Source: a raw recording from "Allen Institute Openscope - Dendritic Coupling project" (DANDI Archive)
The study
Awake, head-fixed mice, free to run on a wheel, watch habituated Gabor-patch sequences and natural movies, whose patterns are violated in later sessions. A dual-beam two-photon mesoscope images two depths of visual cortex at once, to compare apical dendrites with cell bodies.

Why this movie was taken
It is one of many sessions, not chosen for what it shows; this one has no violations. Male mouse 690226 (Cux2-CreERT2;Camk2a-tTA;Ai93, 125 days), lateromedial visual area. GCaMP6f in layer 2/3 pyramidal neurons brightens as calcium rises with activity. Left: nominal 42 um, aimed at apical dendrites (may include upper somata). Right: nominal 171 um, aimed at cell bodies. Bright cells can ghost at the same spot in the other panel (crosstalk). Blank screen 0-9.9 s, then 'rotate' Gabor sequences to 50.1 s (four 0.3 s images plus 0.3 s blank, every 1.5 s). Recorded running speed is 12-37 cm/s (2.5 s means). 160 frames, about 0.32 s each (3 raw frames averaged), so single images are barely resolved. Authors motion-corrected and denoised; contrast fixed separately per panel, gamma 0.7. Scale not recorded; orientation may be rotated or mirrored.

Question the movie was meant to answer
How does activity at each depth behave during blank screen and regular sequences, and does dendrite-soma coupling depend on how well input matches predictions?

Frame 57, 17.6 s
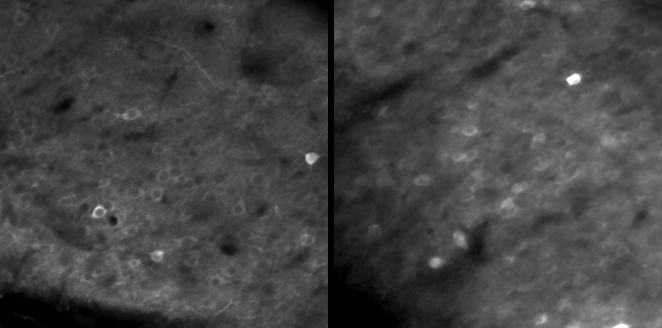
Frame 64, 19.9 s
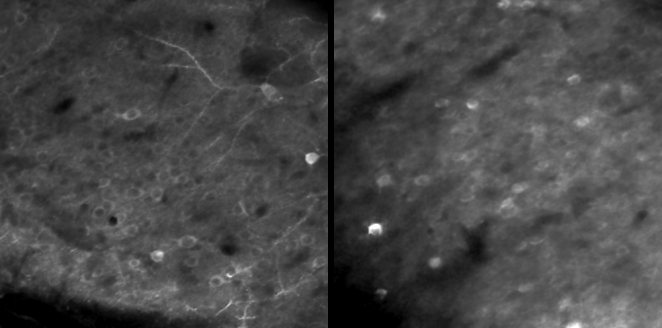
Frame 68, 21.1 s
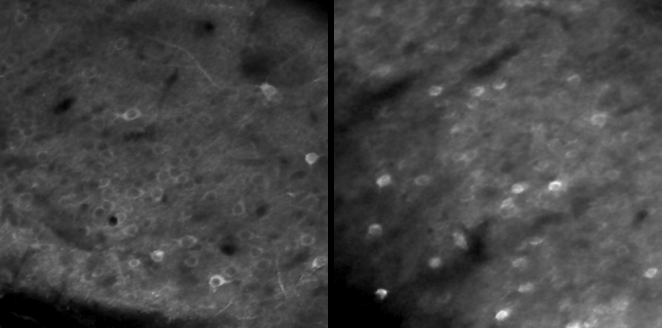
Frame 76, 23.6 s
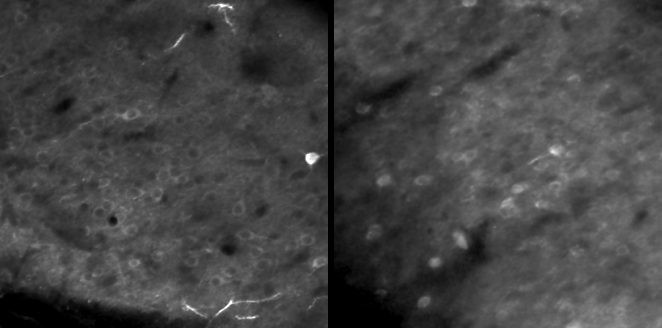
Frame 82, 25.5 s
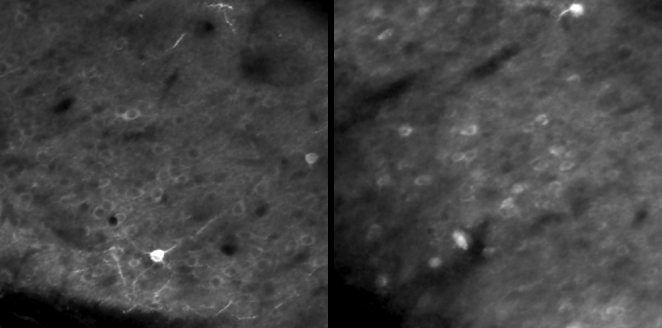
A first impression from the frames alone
In one candidate branch-soma pair the branch leads the soma in two separate episodes. Seen: the long branch is visible at 17.0-17.6 s, when its presumed parent soma is hardly raised. The soma is faint at 18.6 s, both are strong at 19.9 s, and the soma outlasts the branch at 21.1-22.7 s. At 31.8 s the branch is again strong with a modest soma, and at 32.8 s the branch is nearly gone with the soma clear. Most other soma-process pairs rise together and differ only in decay. Known: electrical signals cross a neuron in milliseconds, so a lag near 1 s is not conduction. Inference: either branch events first occur with few spikes and firing follows, a dendrite-led case directly relevant to the study's coupling question, or the branch belongs to another cell sharing drive. Faster dendritic decay explains the later fade but not the early branch signal at 17 s.

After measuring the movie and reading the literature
One branch's early glow is whole-cell, under half second
A dendrite that seemed to light up about a second before its cell body is visibly part of that cell; it led by only 0.1-0.3 seconds in one slow event, when all the cell's other measured branches led too, and by almost nothing in a second, sharper event.

The reader saw a long dendrite light up about a second before its presumed cell body, twice. The two do belong together: activity maps show the branch running through a thin link into the soma, with further branches leaving the same cell. A z-stack would be final proof.

The timing is smaller than it looked. In the first episode the branch is above random paths of the same shape at 17.0 s, when the soma is at 3% of its peak. By 17.6 s the soma is at 26% against 30%. The branch leads by 0.2-0.3 s at one fifth of the rise and 0.14-0.2 s at half rise, and not at three quarters. In the second episode both reach half rise within 0.1 frame. Among four onsets in this one cell, the lead at half rise exceeds half a frame in one.

Nor is it special to this branch. In the slow onset all seven measured segments rise before the soma, and the upper branch is later than six of six others at one fifth and five of six at half rise. Activity starting in the upper branch and spreading to the soma would not look like that.

The best explanation is a global event read through a slow soma. The soma decays more slowly than its branches here, and in seven of eight other usable pairs. A zero-lag model with a slow soma fits both episodes (R2 0.91), against 0.60 for a lag near 1 s, and for the upper branch zero lag also predicts best from one episode to the other. A slower compartment trails a gradual ramp but not a sharp step (inference).

This is not complete. The model puts the foot of the somatic rise about a frame too early; the lower-left and basal segments lead by more than it gives; the right branch prefers a one-frame lag in one of two cross-tests; and a convex indicator response made the fit worse. A dendrite-wide rise before firing therefore stays possible for this one event. So does an effect of denoising and three-frame averaging, which could create or enlarge a lead of this size and cannot be tested here.

In two other movies of this mouse, seven of seven pair-events had half-rise lags within 0.3 frame, although weak events in this movie scatter by up to 0.9.

Slower somatic rise and decay is reported for layer 5 visual cortex (PMC6974354), and independent dendritic activity is rare in layer 2/3 (PMC6821494). No paper for this dataset was found. What is left is one layer 2/3 example, and a caution: first visibility in images exaggerates dendritic leads.

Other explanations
Upper branch drives the soma (the reader's first reading): about 3%. Against: in episode 1 it is among the last branches to rise; essentially no lead in episode 2.
Whole-tree dendritic calcium shortly before strong firing: about 12%. For: 7 of 7 segments lead in the slow onset, some by 1.5-2 frames at half rise, more than the slow-soma model gives. Against: one event in one cell; slow drift and neuropil contribute, since drift correction shortens several leads (basal 2.46 to 1.27 frames at 20%).
Preprocessing makes or enlarges the residual lead: about 8%. Denoising could spread a thin process's signal in time, and averaging 3 frames limits timing to about 0.3 s. Not testable without raw frames.
Branch of another cell with shared drive: about 2%. Against: continuous link and shared time course.
Contribution to any of these: a faint broad soma is harder to see than a line (inference). A blob at (241,81) beside the link is probably crosstalk from a bright deep cell and may inflate the link's lead.

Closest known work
Nearest: PMC6974354 (opened, passages). Awake mouse V1, layer 5, GCaMP6s: rise and decay of calcium events were slower in the soma than in dendrites, and 1.4% of tuft events lacked a somatic event. Same: slower soma, coupled events. Differs: layer 5, V1, semi-simultaneous planes. New here: only one layer 2/3 example in LM, with soma and several branches in one plane.
PMC6821494 (opened, passages): independent dendritic activity was rare in layer 2/3; soma and dendrite decay differ. Differs: motor cortex, task.
PMC6664352 (opened, passages): review; larger somatic volume, slower decay.
PMC13475495 (opened, passages): CA3; fast dendritic spikes often precede a rise in cell activity, a dendrite-led case in another region.
PMC10860604 (opened, passages): related stimulus study, no same-cell pairs.

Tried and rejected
Soma background (three choices): half rise shifts by about 0.1-0.2 frame. Baseline (three choices): the lead in episode 1 survives, so it is not only drift. Random paths: early signal survives. Convex response: rejected as the cause of the residue.
Measure against itself: over the whole of episode 1, normalised to the later peak, half rise is upper 59.36 and soma 58.38, so the soma is then first; the sign depends on which hump sets the peak.
Control scatter: in this movie, cell (119,218) gave half-rise lags of 0.00 and 0.16 frame (near) at frames 84 and 131, but 0.81-0.89 at weak or partial events (113, 117 near), 0.04 at 117 far and -0.10 to 0.64 at 148. Cell (157,255): -0.56 to -0.03 over 7 events. Cell (311,158): -0.36 and -0.51. At 20%, control lags reach 1.65 frames.
Decay test: 2 pairs gave no usable half-time, and the near segment of cell (119,218) picked frame 124 and was equal.
Unresolved: the soma mask rises at frames 85-87 (331 units) with upper only 10. A process lit at frame 84 belongs to cell (119,218) and ends here; its overlap, another source or a real soma event without branches are all open.

